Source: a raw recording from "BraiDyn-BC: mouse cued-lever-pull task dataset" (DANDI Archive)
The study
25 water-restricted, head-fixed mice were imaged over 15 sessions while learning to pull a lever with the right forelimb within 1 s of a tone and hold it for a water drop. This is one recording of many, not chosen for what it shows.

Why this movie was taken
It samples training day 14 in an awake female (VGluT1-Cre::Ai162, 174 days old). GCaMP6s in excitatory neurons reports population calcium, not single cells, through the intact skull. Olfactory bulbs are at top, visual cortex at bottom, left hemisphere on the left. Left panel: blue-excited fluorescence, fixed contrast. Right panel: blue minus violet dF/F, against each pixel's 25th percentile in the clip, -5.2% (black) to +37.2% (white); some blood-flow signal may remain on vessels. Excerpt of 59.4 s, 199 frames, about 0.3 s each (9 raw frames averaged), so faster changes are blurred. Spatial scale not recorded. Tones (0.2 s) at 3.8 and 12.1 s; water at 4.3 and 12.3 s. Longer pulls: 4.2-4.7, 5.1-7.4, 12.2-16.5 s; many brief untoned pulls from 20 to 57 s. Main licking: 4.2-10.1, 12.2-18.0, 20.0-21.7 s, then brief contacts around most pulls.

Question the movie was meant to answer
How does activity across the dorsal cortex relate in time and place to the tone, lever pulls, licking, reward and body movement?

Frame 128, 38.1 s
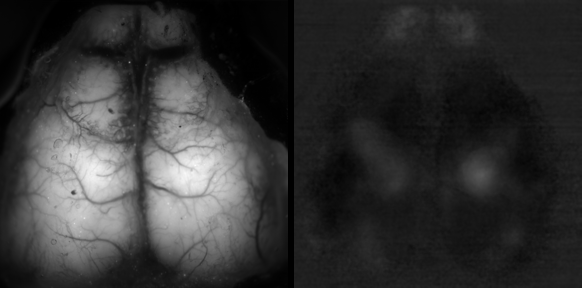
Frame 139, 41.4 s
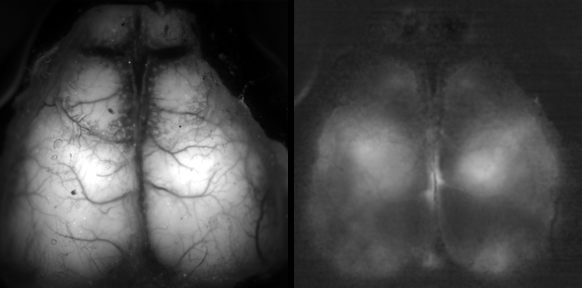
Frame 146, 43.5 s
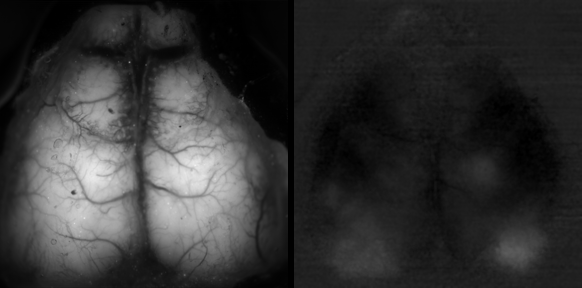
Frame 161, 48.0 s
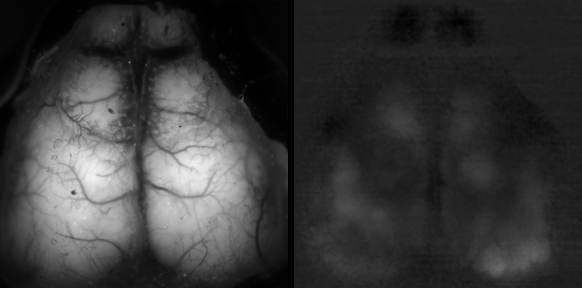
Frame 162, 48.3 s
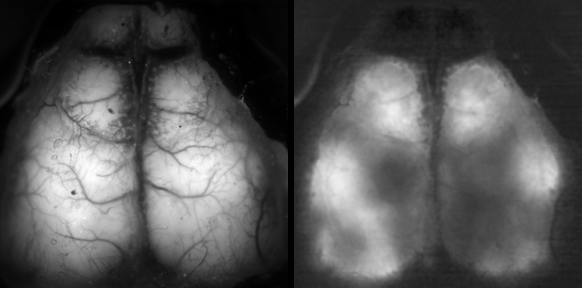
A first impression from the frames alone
Compact right medial focus paired with a broader left anterolateral response suggests diagonal limb bracing. From about 37 to 49 s the right limb response is a compact round focus (37.2, 38.1, 40.5, 47.4, 49.2 s), while the left is more diffuse or extends anterolaterally, clearest at 38.1 and 40.5 s. It recurs around successive untoned pulls, and the right focus remains faintly visible in quiet cortex at 39.0, 43.5 and 48.0 s. By somatotopy the right medial site could be left hindlimb and the left anterolateral site right forelimb. Quadrupeds are known to support a lifted or loaded forelimb through diagonal limbs, so a mouse pulling with the right forelimb may brace with the left hindlimb. This would explain the stronger right side better than general arousal. The limb assignment is inference.

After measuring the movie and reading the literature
One-sided limb-cortex spot, not shown as bracing
In one 18-second episode a small patch of right cortex, probably for the left hind leg, became more active relative to its twin; the shift was not tied to right-paw lever pulls across six movies, so bracing by the diagonally opposite leg is not supported, although no leg was measured.

No limb was mapped, filmed below the upper body or weighed separately, so hindlimb identity and bracing cannot be tested here. The cameras and the single uncalibrated load cell do not reach that question.

The picture itself is real. From 36.6 s a round medial spot in the right limb cortex gains on its left twin and keeps the lead for about 18 s. From 37 to 50 s it leads by 4.3% in every frame, after averaging -1.1% before. It is a spot, not a hemisphere offset, and the left is broader, as described. Motion is negligible. The display zero is each pixel's own percentile over the excerpt, which can change the absolute lead (from +1.3 to +6.2% across 12 baselines) but not the shift of about 5.5%. Subtraction of violet did not create it, since uncorrected blue shows it, with some saturation. Averaging to 0.3 s could hide brief lags at pull onset, but cannot make an 18 s state. A one-minute excerpt gives one episode, and a null model that includes it is not significant (p = 0.37).

A diagonal brace at every right-paw pull should give the right site an advantage at pulls. Only 9 of 19 pulls show it, and 0 of 6 movies show a mean rise, although both sides clearly respond. The right leads in 1 of 13 long held pulls over four mice, 0 of 6 in this mouse. In the same mouse on day 3, during a right-paw hold, the left site is the bright compact focus and the right shows the anterolateral band, the mirror image.

Some measurements do not help my reading. All 7 pulls in the window are followed by right dominance, against 1 of 10 earlier, and a small onset effect there (+0.65 +/- 0.65%) is not excluded. Mean signs fit a diagonal. The coupling test is null once hemisphere-wide asymmetry is removed. The load sensor does not follow the asymmetry (r = -0.05), which does not favour a stance change either.

My preferred account is a paired medial limb module, seen in 3 of 3 sessions of this mouse, that is usually bilateral and now and then one-sided, with either side leading. A stance or foot-contact cause is inference; a central fluctuation remains possible. Nearest in print is PMC6510533, where ongoing activity is largely bilateral; what remains new is one descriptive episode and its mirror case. Lower-body video or four-paw force with limb mapping would decide.

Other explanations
1. Diagonal brace at every right-paw pull (first reader): 0.03. For: window means have the predicted signs (medial R-L +4.2, left anterolateral +2.1). Against: 9 of 19 pulls positive, 0 of 6 movies with a mean rise, right lead in 1 of 13 held pulls.
2. Diagonal left-hindlimb loading only during this run of pulls: 0.12. For: 7 of 7 window pulls and the gaps right-dominant. Against: load sensor r = -0.05; no frame-by-frame diagonal coupling. That test predicts a negative hindlimb-forelimb asymmetry correlation. Raw values were positive (+0.48 window, +0.57 and +0.39 other sessions), but with hemisphere-wide asymmetry removed they are -0.03, +0.22 and +0.08, and -0.18 over the whole clip. It is therefore a null test, not evidence against.
3. Central one-sided fluctuation without limb change: 0.17. Not separable here.
4. Optics, baseline or mirror misplacement as sole cause: 0.03. The shift is about 5.5% under 12 baselines and survives the ROI grid.
5. Blood-flow remnant: 0.05. Round, also in uncorrected blue; violet not separately available.

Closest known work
NEAREST: PMC6510533 (opened in passages). Ongoing widefield activity in mice is largely bilateral, strongly so in S1 and near the midline. Same: high left-right correlation. Left as new: one 18 s one-sided medial limb focus during a lever task, and a mirror case in the same mouse; both descriptive.
PMC9671502 (opened in passages): self-initiated right-paw lever pulls with widefield imaging and paw tracking; no hindlimb tracking in passages read.
PMC8805610 (opened in passages): cats shift load among four force plates before forelimb reaching; the passages read do not establish a diagonal hindlimb rule, and there is no cortical imaging.
PMC10097678 (opened in passages): forelimb proprioception; hindlimb S1 silenced as a control area.
PMC13485463 (opened in passages): unilateral forepaw force activates sensorimotor cortex bilaterally with contralateral bias.
PMC6814845, PMC3400596: abstract openings only, not opened.

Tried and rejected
Left ROI grid, uncorrected blue, motion and re-baselining did not remove the shift. Frame-by-frame diagonal test: the positive coupling I first counted against the diagonal is mostly hemisphere-wide and vanishes after removing it, so it is withdrawn as evidence. Lagged correlation of the two asymmetries is 0.33 at 1.2 s over the clip and 0.14 in the window, but -0.37 in the window at zero lag: mixed. Phase-randomised null not significant, p = 0.37. First ICA display was unreadable, redone in a check. A search was refused, so the literature search is short.

